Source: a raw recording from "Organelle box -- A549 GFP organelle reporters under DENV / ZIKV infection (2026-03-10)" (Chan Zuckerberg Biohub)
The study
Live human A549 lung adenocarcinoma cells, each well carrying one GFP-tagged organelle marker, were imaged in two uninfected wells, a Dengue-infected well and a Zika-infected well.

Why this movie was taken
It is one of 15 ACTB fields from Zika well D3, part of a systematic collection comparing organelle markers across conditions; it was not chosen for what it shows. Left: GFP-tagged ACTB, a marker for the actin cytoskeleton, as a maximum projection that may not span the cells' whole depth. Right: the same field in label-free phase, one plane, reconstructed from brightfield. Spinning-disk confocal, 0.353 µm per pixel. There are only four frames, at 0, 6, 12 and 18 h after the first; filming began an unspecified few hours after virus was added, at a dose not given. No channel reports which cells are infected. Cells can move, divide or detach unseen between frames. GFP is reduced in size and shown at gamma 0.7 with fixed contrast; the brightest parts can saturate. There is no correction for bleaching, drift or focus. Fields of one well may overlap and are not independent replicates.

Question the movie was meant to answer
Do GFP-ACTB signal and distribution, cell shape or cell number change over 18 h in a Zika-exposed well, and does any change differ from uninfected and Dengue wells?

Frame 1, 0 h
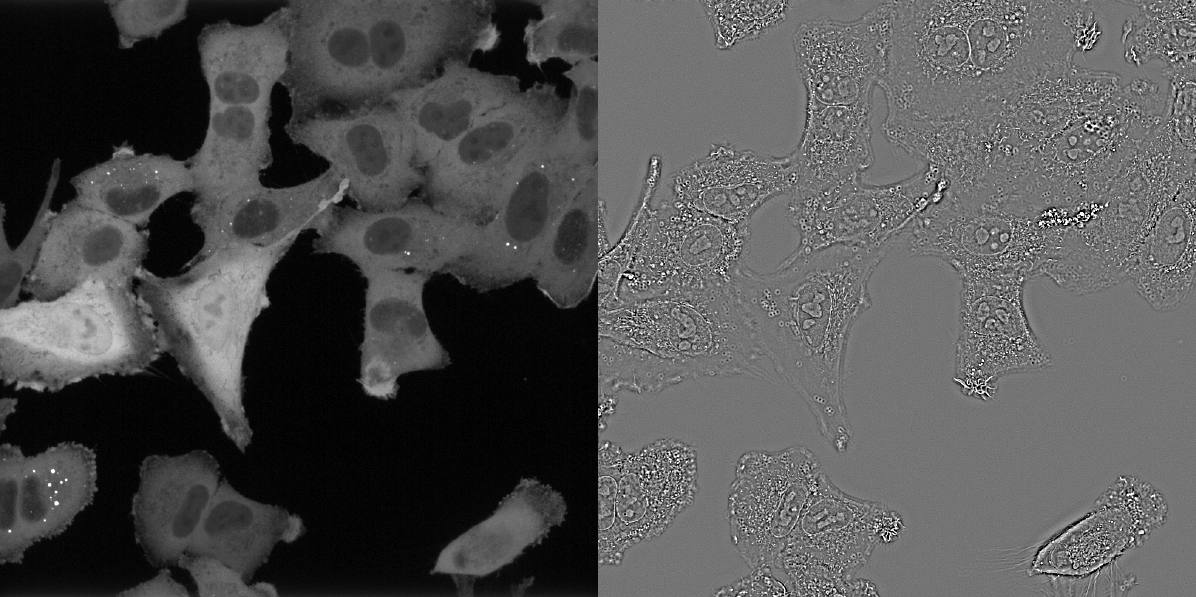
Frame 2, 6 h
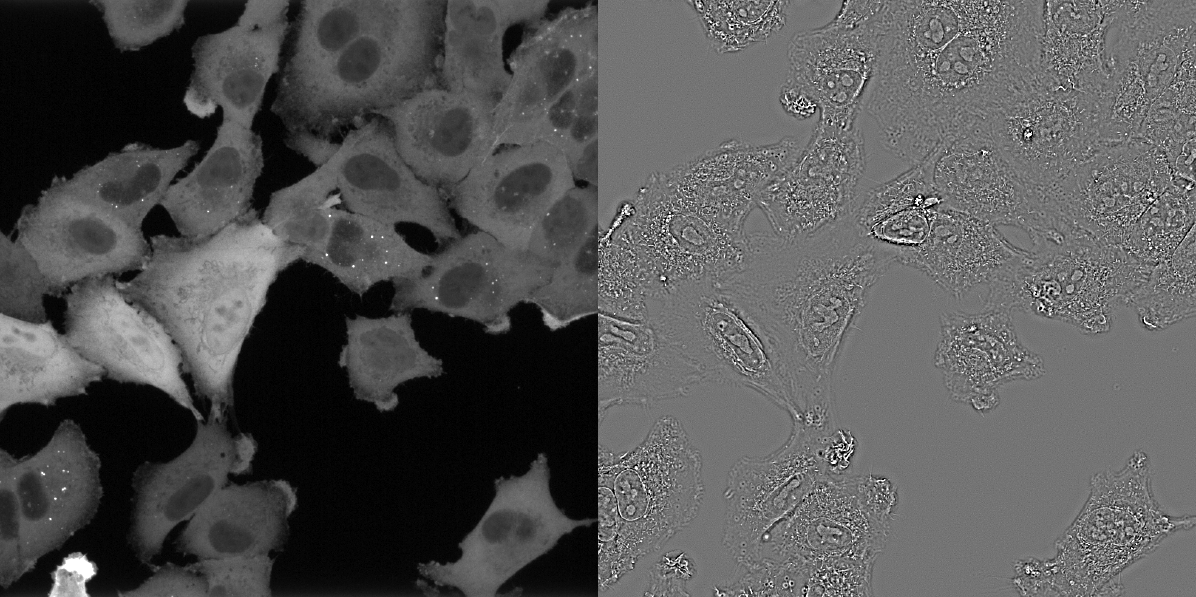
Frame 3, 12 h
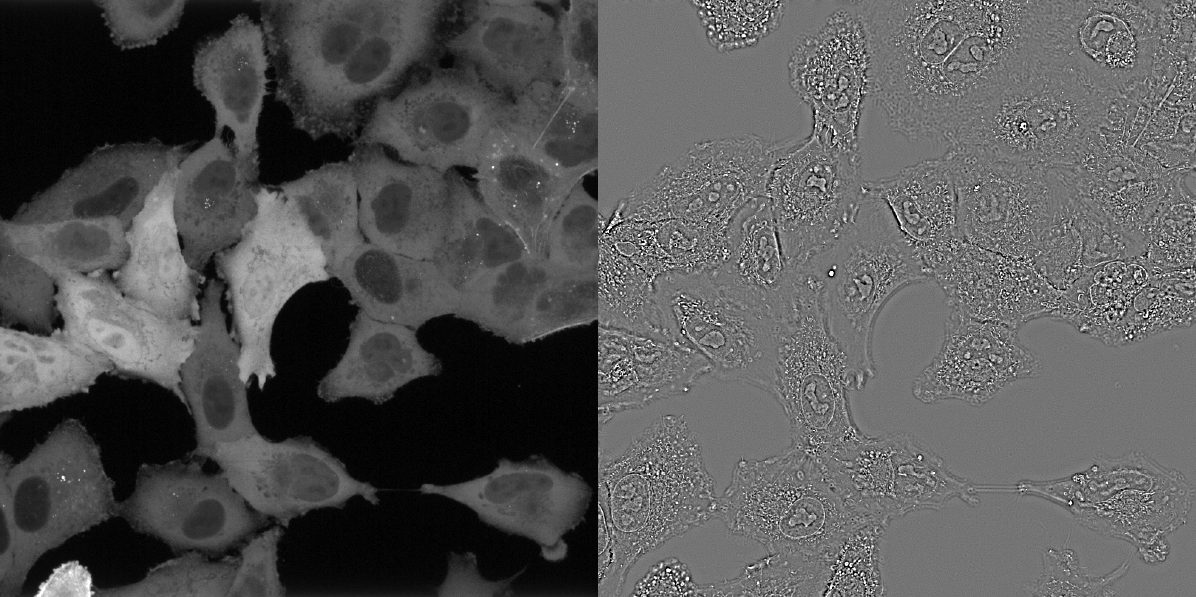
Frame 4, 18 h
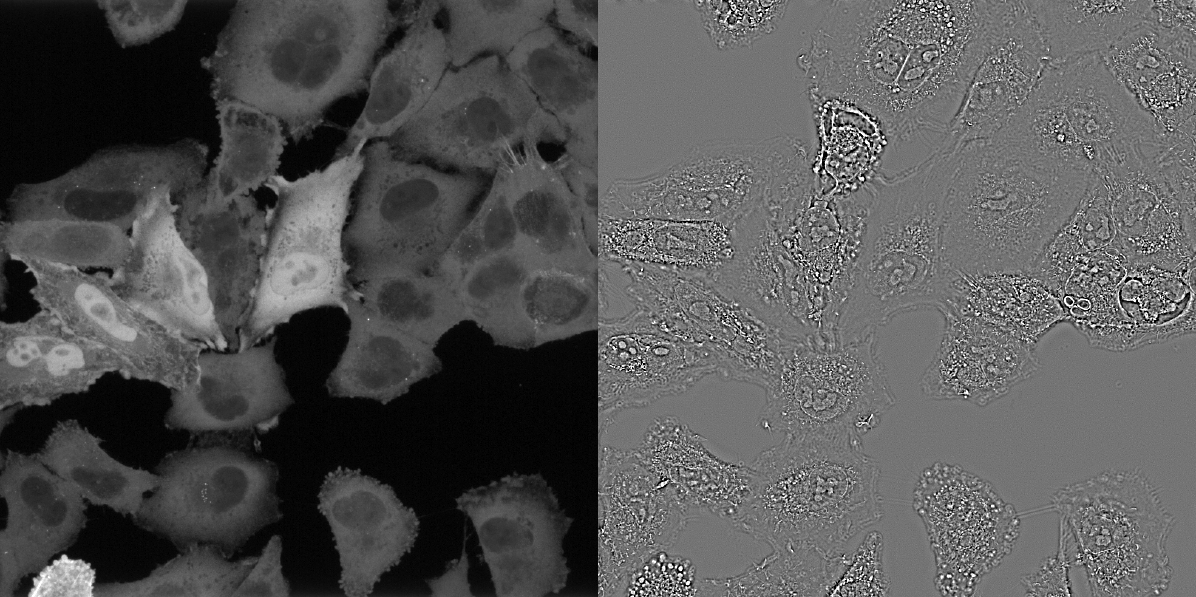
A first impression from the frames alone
A perinuclear zone excluding GFP-ACTB progressively sharpens in one cell and acquires a brighter core. Frames: the zone is faint at 6 h and deepens at 12 and 18 h, when it is sharply bounded with a small brighter centre. It can be followed in one recognisable cell, so this is a time course and not a comparison between cells. Known: flaviviruses gather ER membranes beside the nucleus. Inference: a dense membrane compartment displaces soluble actin, and the core may be a centrosomal or Golgi-associated actin pool or trapped cytoplasm. If it holds up, exclusion of a soluble marker could be a label-free readout of replication compartments.

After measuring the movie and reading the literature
Actin-poor zone forms beside nuclei after Zika
In two cells followed for 18 hours in a Zika-exposed well, a patch beside the nucleus increasingly kept out tagged actin (one patch ended with a small brighter spot inside), which resembles a virus-built membrane compartment already known from stained cells, although nothing in the movie shows that these cells were infected.

First, what is missing. No viral, ER or centrosome label exists in these data, so whether these cells are infected, and what the zone is made of, cannot be tested. The field-level comparison (3 infected, 3 uninfected) is not significant (p = 0.2), and I have no reliable time course from followed uninfected cells.

What is seen: in the named binucleate cell, GFP-actin beside the nuclei falls to 0.89, 0.82, 0.68 and 0.58 of the cell's cytoplasm at 0, 6, 12 and 18 h. Shifting the sampling discs and changing the reference keeps the order (0.91, 0.82, 0.70, 0.65). Phase shows granules and droplets there, not a nucleus. The brighter core is 1.38 times its surround and about 3 µm wide, but it is seen in one frame and stays below cytoplasmic level. One cell in a second Zika field follows the same course. A maximum projection of uncertain depth could hide or exaggerate a zone, or place an overlying fold as the core; it is less likely to give a one-sided, bounded and deepening zone in two cells.

Across cells at 18 h, label-hidden scoring found clear zones in 13 of 28 cells of the infected fields (Zika 6 of 14, all in one field; Dengue 7 of 14) and 2 of 38 of the uninfected fields; at 0 h, none of 49. Without the discovery field it is 7 of 17, all Dengue. I had seen the fields beforehand, each virus has one well, and cells of a field are not independent. An automatic ring score gave only a trend at 18 h (p = 0.057) and a small difference already at 0 h.

The likeliest explanation, about 65%, is the known replication compartment displacing cytosol. In Zika-infected SNB19 cells the ER condenses beside a concave nucleus between 12 and 24 h, usually as a ring with the centrosome in its core (PMC8699624). In A549, Zika replication vesicles gather on one side of the nucleus at the microtubule-organising centre. Place, timing and, in one cell, a core match. The main rival is the normal Golgi-centrosome region, which gave 2 clear and 13 faint zones among 38 uninfected cells.

The biology is known. What remains new, if it holds, is following the compartment live through loss of a diffuse GFP signal, in 2 cells so far; I found no report of this in the open titles, abstracts and passages searched. Staining dsRNA or NS3, ER and gamma-tubulin in the same cells after filming, with a plain GFP line and truly blinded scoring of all fields, would decide.

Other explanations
1. Ordinary Golgi/centrosome area, which also excludes cytosol, or its normal growth with time. For: 2/38 clear and 13/38 faint in uninfected cells at 18 h, against 0/27 clear at 0 h; one uninfected cell followed for three frames read 1.14, 0.80, 0.72, though its discs touch the cell edge or nucleus and no bounded zone is visible. Against: 13/28 v 2/38. Probability 0.18. 
2. Aggresome or ER-stress compartment at the centrosome that is not itself the replication site. For: aggresome features in Zika-infected A549, where they coincide with the replication vesicles. Cannot be separated here. 0.09. 
3. Nuclear lobe, micronucleus or overlapping cell. For: several tiles scored clear are near lobed nuclei, and the ZIKV_10 zone at 18 h is as dark as its nucleus (0.48 v 0.53). Against: no envelope or nucleoli in phase for the two followed cells. 0.04. 
4. Projection depth, focus or cell thinning. For: the projection may not span the cell, and no focus correction was made. Against: the loss is local, bounded and one-sided. 0.04. 
Core: perinuclear or centrosomal actin, trapped cytosol, or a fold or vesicle over the zone in the projection; all open.

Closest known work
Nearest: PMC8699624 (opened). Same: compartment beside the nucleus, 12-24 h maturation, toroid with the centrosome in its core; ZIKV, with DENV2 slower. Differs: SNB19 cells, viral, ER and microtubule markers; no exclusion of soluble actin in the passages read. 
PMC13288479 (opened): A549, Zika and West Nile, one-sided vesicle cluster at the MTOC with vimentin cage; fixed cells. 
PMC10754076 (opened): live ER clusters converging into perinuclear compartments; ER reporter, no cytosol exclusion or core in the passages read. 
PMC13517270 (opened): NS3 alone builds a similar structure; toroid consistent only with MR766; strain here unknown. 
PMC10766649 (opened): phalloidin F-actin gathers near the nucleus in Zika-infected cells, opposite in direction, but it stains filaments while this reporter is mostly diffuse. 
PMC8435300 (opened): tomography of Zika factories of deranged ER, cytosol outside unaltered. 
PMC11166935 (abstract only): label-free live remodelling by SARS-CoV-2. 
Left as new: loss of a diffuse GFP-actin signal followed live beside the nucleus (2 cells), with no viral or ER label.

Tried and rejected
Ring-sector darkness score: tracks the eye-scored clear tiles (0.69 v 0.80, p = 0.0007) but does not separate conditions convincingly and differs at 0 h. 
Darkest-disc search in 8 followed cells: failed as a test. It picked cell margins and neighbours, and in the ZIKV_10 cell at 18 h took the zone itself for nucleus (0.77, 0.71, 0.61, 0.78). One uninfected cell gave a false fall (0.89, 0.84, 0.60, 0.58) after a bright neighbour entered the reference area. Two other uninfected cells stayed at 0.80-0.94 and one three-frame cell at 0.73-0.81. 
Hand discs in 3 uninfected followed cells: no bounded zone by eye, but many discs clip the nucleus or edge (ratios 0.72 to 1.73), so these are not a usable negative time course. The ZIKV_10 0 h value in that call (1.26) is invalid for the same reason. 
Phase mean and SD and the blob filter for the core in earlier frames: uninformative. 
Automatic detection lost many cells in ZIKV_10 and very bright cells; 23 of 138 tiles were not usable nuclei. A third nucleus, saturation and bleaching were rejected for the named cell.

